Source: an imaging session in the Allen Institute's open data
# One picture in eight lifts the suppression of VIP cells in a patch of primary visual cortex

For an hour a head-fixed mouse ran on a disc while eight photographs flashed before her, each repeated about a dozen times before the next took over. Seven of them kept the VIP interneurons in a patch of her primary visual cortex nearly quiet. The eighth did not. When it came round, most of the cells climbed together over several seconds to three times their usual level, and they stayed there until the picture was replaced.

VIP cells are best known for reporting that an animal is moving or aroused, and these fell almost silent when the mouse settled to rest. But she seldom rested, and the picture predicted their activity far better than her speed did. A plain grey screen left them about as active as the eighth picture. The session suggests a population that is ready to fire in an active animal, is held down by most of what the eye sees, and escapes when the visual input lets it.

## The circuit and the experiment

VIP cells, named for the vasoactive intestinal peptide they make, are inhibitory neurons concentrated in the upper cortical layers. Other work has shown that they inhibit somatostatin interneurons, which in turn inhibit pyramidal cells. Active VIP cells can therefore make the local network more responsive. Somatostatin cells also inhibit VIP cells, so the two types form a seesaw. Faint gratings favour the VIP side, whereas high-contrast gratings drive somatostatin cells and suppress VIP cells (Millman et al., eLife, 2020). Experience matters too. Novel pictures excite VIP cells, while familiar pictures suppress them and leave them ramping up between flashes (Garrett et al., eLife, 2020).

Here 24 VIP cells were imaged 175 µm below the surface, in layer 2/3 of a 174-day-old female mouse. She had been trained to lick when a picture changed, using a different set of pictures. She had met the present set in five earlier sessions, so it was no longer new. On this day the lick spout was withdrawn and nothing was rewarded.

Each flash lasted 250 ms and was followed by 500 ms of grey. The picture changed 357 times, and 195 flashes were omitted. Five minutes of grey came before and after, and ten showings of a 30-second film ended the session. The mouse was moving for 86% of the picture hour, and her median speed was 25 cm/s.

Activity is given as the percentage rise in a cell's calcium fluorescence above its quiet baseline (ΔF/F). Some cells brightened or dimmed by a quarter or more over the session, probably as the focus drifted, so comparisons close in time are safest. A trace of screen light reached the microscope and confirmed the flash times to about 32 ms. Pictures are named by their catalogue numbers. They were not available to inspect, and no other cell type was recorded, so every mechanism offered below is an inference.

## 1. Most of the cells share one favourite picture

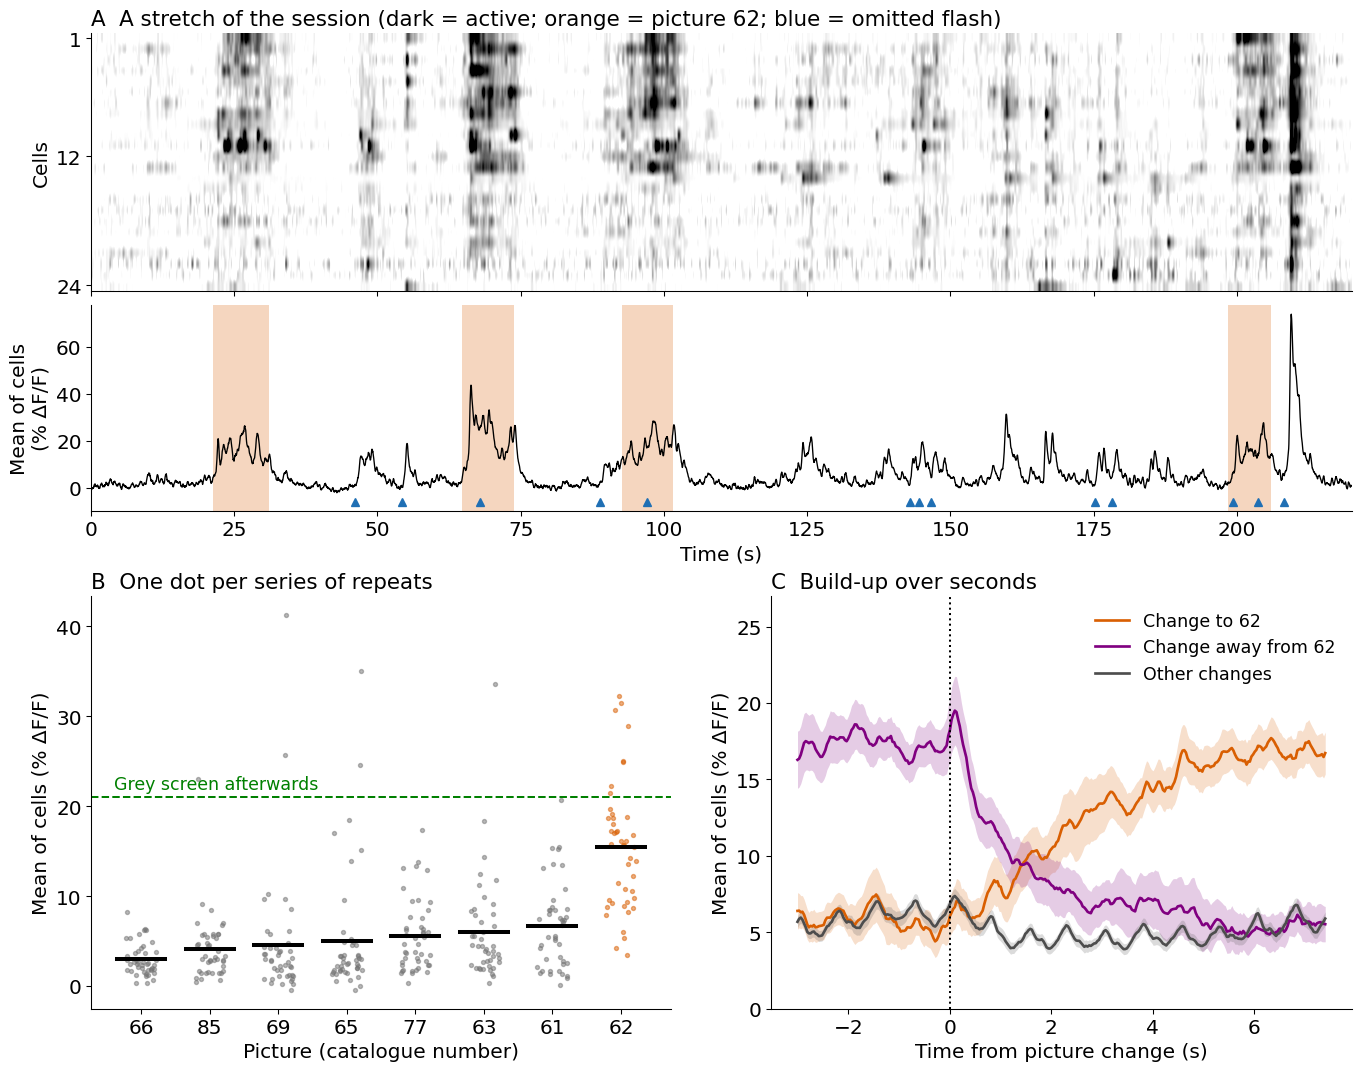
From the fifth flash of a series onward, the population averaged 15.5% ΔF/F during picture 62. The other seven pictures gave between 3.0% and 6.6%, with a mean of 5.0%. Panel A shows a hand-picked stretch of the recording, and panel B shows every series. Picture 62 was the best picture for 17 of the 24 cells. Seventeen cells were significantly more active with it than with the rest, and only one was less active. None of 5,000 shuffles of the picture labels came near the population difference. Picture 62 occupied 13% of the hour but accounted for 44% of the time the population spent in its top twentieth of activity.

The effect took seconds to develop (panel C). Leaving aside omissions, activity was an ordinary 6.5% on the first flash, 11.3% on the fifth and 16.5% on the ninth. It rose from the early to the late flashes in 38 of 44 series, reaching halfway in about two seconds. When another picture took over, activity fell halfway in about one second, although these two times are too uncertain to call different. The calcium signal is sluggish and smooths both transitions, but the estimated firing behind it also kept growing. The climb could reflect either repetition or simply the time since the last suppressing picture.

The mouse's state does not account for this. She ran at 21.7 cm/s during picture 62 and 22.4 cm/s during the others, and her pupil diameter differed by 1%. Allowing for speed, pupil, brain motion and elapsed time left the difference intact. It was present in each third of the hour and in series without omissions. It also survived full subtraction of the glow from surrounding processes (13.9% against 4.7%).

A preference shared so widely probably comes from a shared input. The simplest guess is that picture 62 has little contrast in the part of the visual field that this patch serves. It would then recruit somatostatin cells poorly, and VIP cells would gain ground on the seesaw with each flash. In keeping with a weak stimulus, it produced the smallest flash-locked pupil oscillation of the eight pictures. That is only a hint, and a history with this particular picture cannot be excluded.

## 2. A blank screen does about as much as the favourite picture

When the flashes ended and the screen stayed grey, the population rose to a mean of 21% and remained high for the full five minutes. All 24 cells were more active than they had been under the seven ordinary pictures. Those pictures had given 4.7% over the preceding ten minutes, with almost the same pupil size and somewhat faster running. The grey period at the start of the session gave about 13%, a less certain figure because the baseline has to be extrapolated back to it.

So the low activity during most of the hour is a suppressed state. Pictures that were on the screen only a third of the time removed roughly three quarters of the signal above baseline seen on the later grey screen. Picture 62 gave 14% in the first quarter of the hour and 18% in the last, each close to the neighbouring grey period. Release from suppression could therefore explain most of its effect.

The cells that gained most from picture 62 also tended to gain most from grey, with rank correlations of 0.4 to 0.7 for nearby times, relative to each cell's own variability. Release is not the whole account, however. Some cells were plainly excited by the picture, as the next finding shows.

## 3. Beneath the shared level, cells keep opposite rhythms

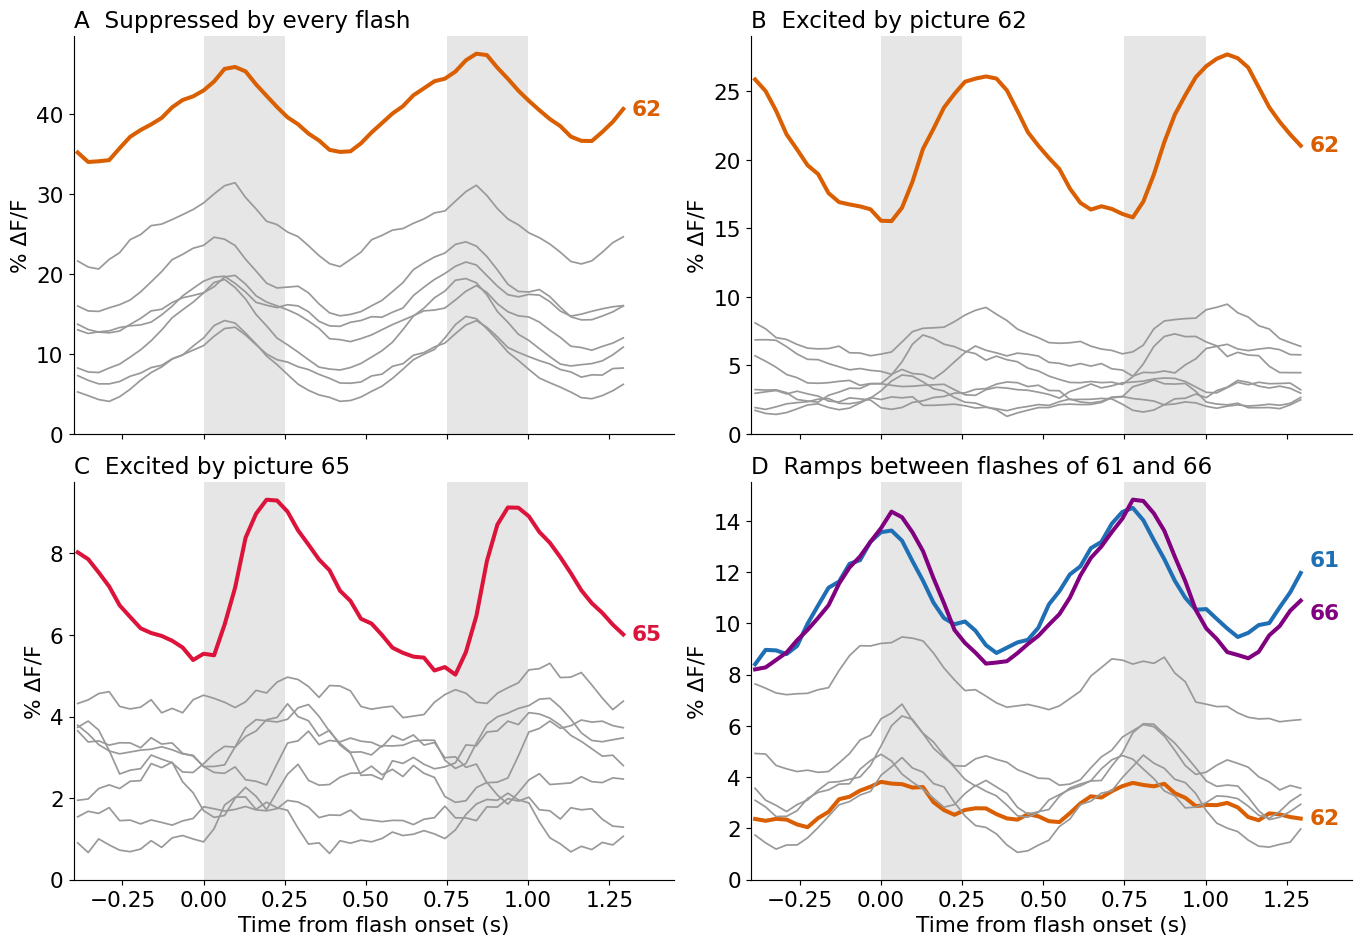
Across the seven ordinary pictures, 12 of the 24 cells fell significantly with each flash and recovered during the following grey. Four rose instead. The balance depended on the picture. Pictures 66 and 85 each suppressed about ten cells and excited almost none, whereas picture 62 suppressed about four and excited at least seven.

The figure shows four distinctive cells, with one line per picture and grey bars marking the flashes. The most strongly suppressed cell (A) dipped with every picture, including 62, yet rode at a much higher level during that picture. Its fast suppression and its slow level appear to be set separately. Another cell (B) had the opposite rhythm, rising by about 8 percentage points with each flash of picture 62.

Two cells were excited selectively by picture 65, beginning about 100 ms after its onset. One (C) rose by 4.0 points and the other by 2.4, in both halves of the hour. They lay on opposite sides of the imaged field and so cannot be one cell seen twice.

The strangest cell (D) was the only one significantly less active during picture 62. It preferred pictures 61 and 66, reaching 10–12% against 3% for picture 62, but it expressed the preference by ramping up after the picture had gone. The next flash of the same picture then cut it off. It was also one of the most independent cells. With stimulus and behaviour accounted for, its fluctuations had a median correlation of 0.08 with those of other cells, against 0.34 for a typical pair (0.23 with surrounding glow fully subtracted).

These cells probably share an inhibitory input while drawing excitation from different local pyramidal cells. A rebound from picture-specific inhibition, or input from cells that respond when a picture disappears, could explain the odd one.

## 4. Omissions recruit nearly every cell, mainly when the mouse runs

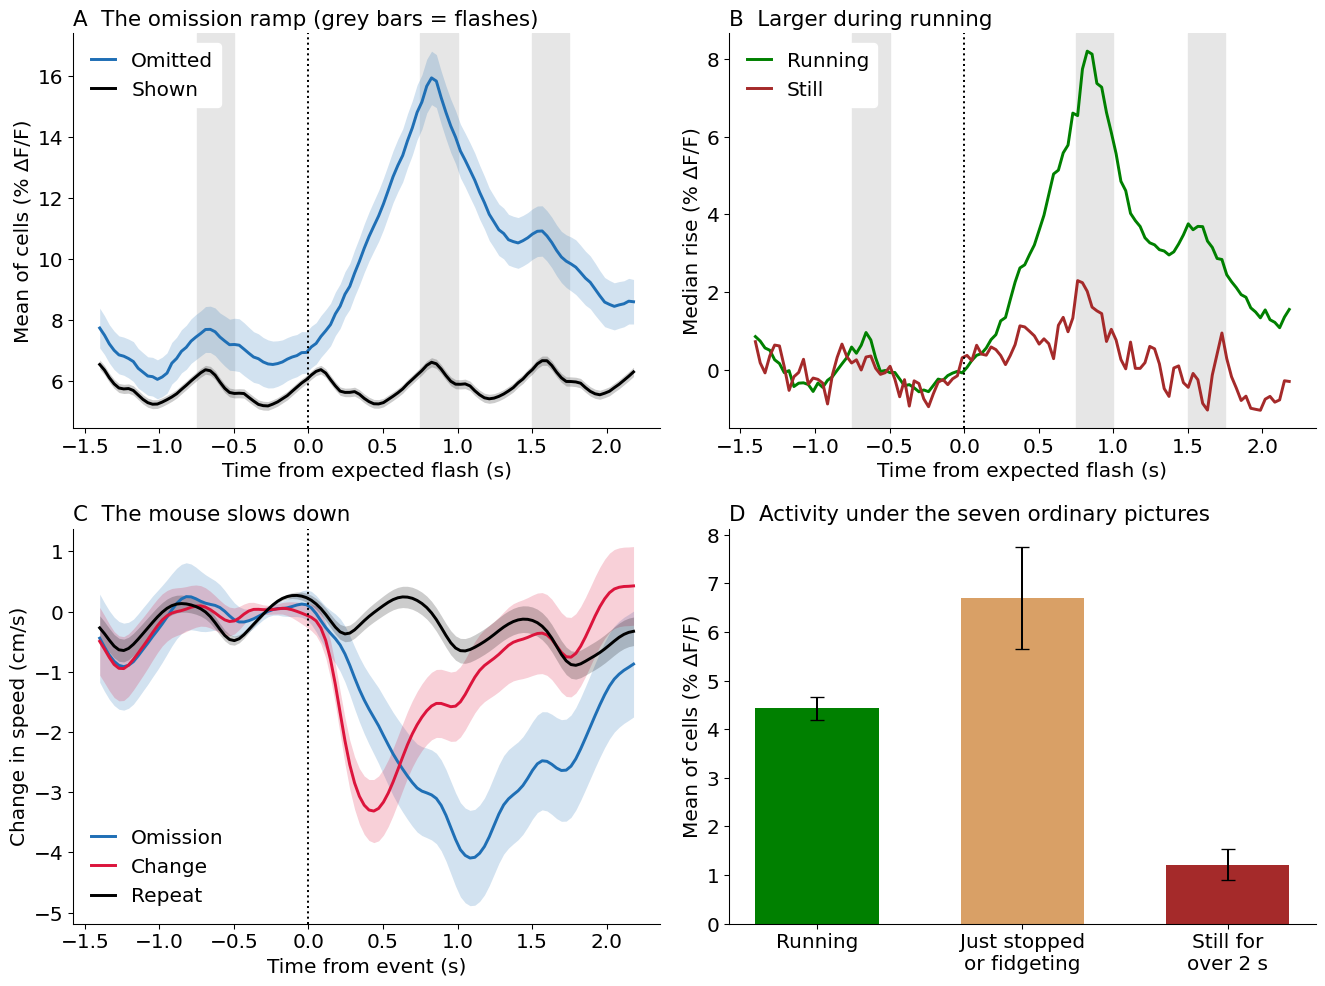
When a flash was omitted, the population rose by 7.0 percentage points before the next one arrived (panel A). The rise was significant in all 24 cells, or in 20 after the harshest subtraction of surrounding glow, although four of the brighter cells supplied half of it. It peaked about 90 ms into the next flash and then dropped. Its size held steady over the hour. This is the pattern described for familiar pictures, which suggests that five sessions had made the newer set familiar to these cells.

The ramp depended on behaviour (panel B). Its median size was 5.4 points over 156 omissions during running and 1.4 points over 24 omissions when she was still, with nearly equal average pupil size. Most of the stops fell in the middle of the hour, but the difference held within that stretch alone. Running may bring VIP cells close enough to threshold for a pause in inhibition to make them fire.

Whether the ramp signals a violated expectation is unsettled. Electrical recordings in this task show firing in visual cortex that ramps from the end of the previous picture straight through the time of the missing flash (Nitzan and Buzsáki, Science Advances, 2025). Here the calcium ramp steepened, from about 3 points per second before the expected flash to 12.5 after it. That could reflect expectation, but cells crossing their firing threshold would look the same. The ramp also varied with the preceding picture, averaging 13 points for picture 61, 10 for picture 66 and 4–8 for the others. This difference is only moderately secure (p = 0.015), but together with the sustained activity on grey it favours recovery from suppression as at least part of the cause.

## 5. The mouse notices a change, and her VIP cells grow quieter

Although she had nothing to gain, the mouse still reacted to the pictures (panel C above). Around half a second after a change she had slowed by an average of 2.8 cm/s, and after an omission by 2.0 cm/s, deepening to 4 cm/s at one second. Ordinary repeats produced no net slowing. The braking did not cause the omission ramp, which was just as large on the 67 running omissions when she did not slow.

The two surprises moved her legs in the same direction but moved her VIP cells in opposite directions. Over 220 changes that involved neither picture 62 nor a nearby omission, the new picture gave only a small initial bump, under one point. Activity then fell from 5.8% before the change to 4.5% on the second and third flashes of the new picture. Eleven cells fell significantly and none rose. At comparable moments without a change, activity edged upward.

These cells were therefore not general detectors of surprise. A fresh picture probably drives unadapted pyramidal cells, and through them the interneurons that inhibit VIP cells. As that pathway adapts, the suppression would ease. The same adaptation could contribute to the slow climb during picture 62.

## 6. Rest quiets the cells, but speed hardly matters

Once the mouse had been still for two seconds, the population was nearly silent. Under the seven ordinary pictures it averaged 1.2% in these settled rests, against 4.4% during running (panel D above). Activity was lower than in nearby running in 22 of 23 rests, and significantly so in 21 cells. Even picture 62 gave only 2–6% in seven of the eight rests it overlapped, though 29% in the other. The pupil narrowed by 9% in settled rests, so movement and arousal cannot be separated.

Merely halting did not quiet the cells. While she fidgeted or had only just stopped, her pupil stayed wide and activity averaged 6.7%. Overall, activity followed the pupil (rank correlation 0.21) better than speed (−0.06). When running resumed, the cells recovered slowly, gaining 3–5 points after two to five seconds.

On held-out stretches of the hour, the sequence of pictures predicted 15% of the flash-to-flash variance in population activity. Omissions and pupil size each predicted about 4% and brain motion under 1%. Running predicted only 1.5%, but settled rests filled just 6% of the hour. Stimulus and behaviour together reached 25–30%. Much of the remainder was shared. Virtually every pair of cells fluctuated together, and distant pairs did so about as strongly as neighbours. This points to a common drive that was not measured, perhaps a neuromodulator or feedback from other areas.

In other work, locomotion boosted VIP responses to small stimuli but not to large ones (Dipoppa et al., Neuron, 2018). Here the gap between running and settled rest was 3 points under ordinary pictures and 9 on the later grey screen (24% against 15%). Large pictures may blunt the drive from running without abolishing it.

## 7. A few cells carry the shared signal, but naming the picture takes many

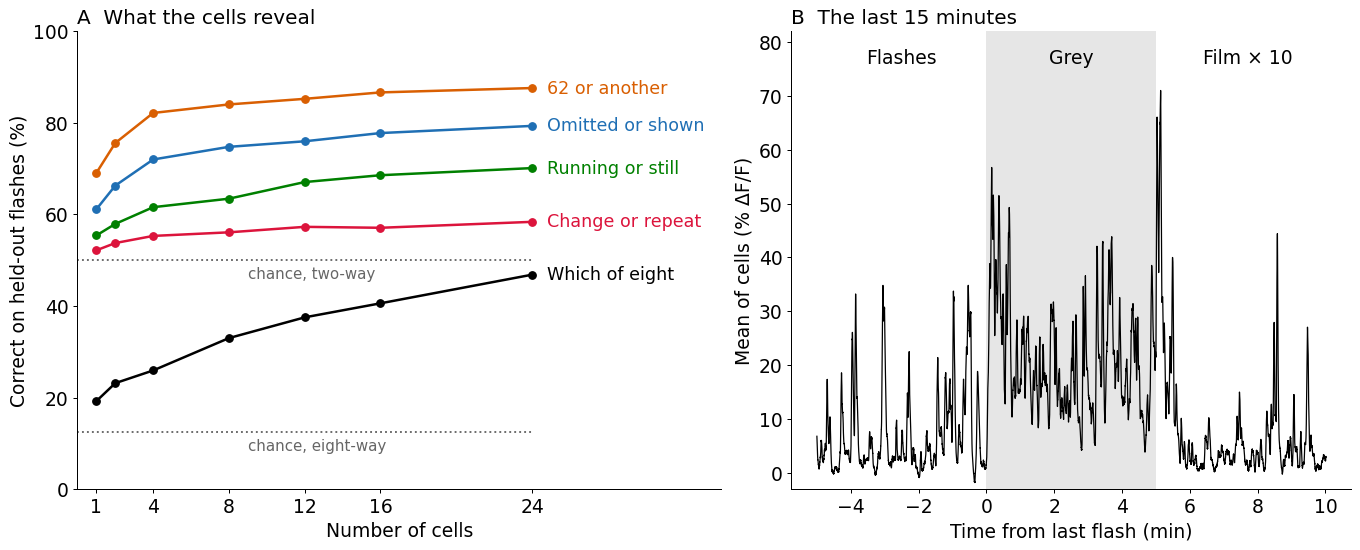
A simple linear readout, tested on held-out parts of the hour, could tell picture 62 from the rest using only the grey gap after a single flash, once a series was under way (panel A). With chance at 50%, it scored 69% with one random cell, 82% with four and 88% with all 24. The best single cell reached 87%. Omissions showed a similar early plateau, at 72% with four cells and 79% with all. The whole population distinguished running from stillness at 70%, and a change from a repeat at only 58%.

Naming the picture was different. With chance at 12.5%, accuracy rose from 19% with one cell to 33% with eight and 47% with all 24, and it was still climbing. Leaving out picture 62, the cells named the other seven 45% of the time, against a chance level of 14%. Their average level alone managed 19%. Running and pupil together were at chance for the eight pictures.

The population thus carries two kinds of message. One is a common level, which almost any handful of cells can deliver. The other is a faint pattern of individual preferences, spread across many cells. The pyramidal cells downstream may therefore be disinhibited somewhat differently for each picture.

## 8. The start of the film brings a single surge

As the film began, the mouse broke from a brief halt into a 45 cm/s sprint, and the cells gave one of their largest surges (panel B above). Activity averaged 54% over the first ten seconds, then fell back to about the grey-screen level, giving 33% over the first showing. On the second showing it was 6%, and it averaged 4.9% across showings two to ten, no higher than under the ordinary pictures. Nearly every cell shared in this decline. On the second showing she was still running, and her pupil, which also follows screen brightness, was nearly as wide (116% of its session median, against 119%).

The very first picture flashes of the session brought a smaller, shorter surge. Each of these happened only once, so novelty, startle, movement and the abrupt end of a long grey period cannot be separated. One guess is that an unexpected new kind of scene triggers an alerting input strong enough to override visual suppression for a short time.

## What this adds up to

In this one mouse, VIP cells were most active when the screen was blank, when a flash went missing, during one particular picture, and briefly when a new kind of stimulus began. Settled rest lowered their activity. If they disinhibit pyramidal cells as they do in other experiments, and if picture 62 is a weak stimulus here, this patch of cortex was turning up its sensitivity whenever its input ran weak in an active animal. That reading makes a testable prediction. Picture 62 should drive the somatostatin cells at this spot less than the other seven pictures do, and a patch serving another part of the visual field might be released by a different picture.

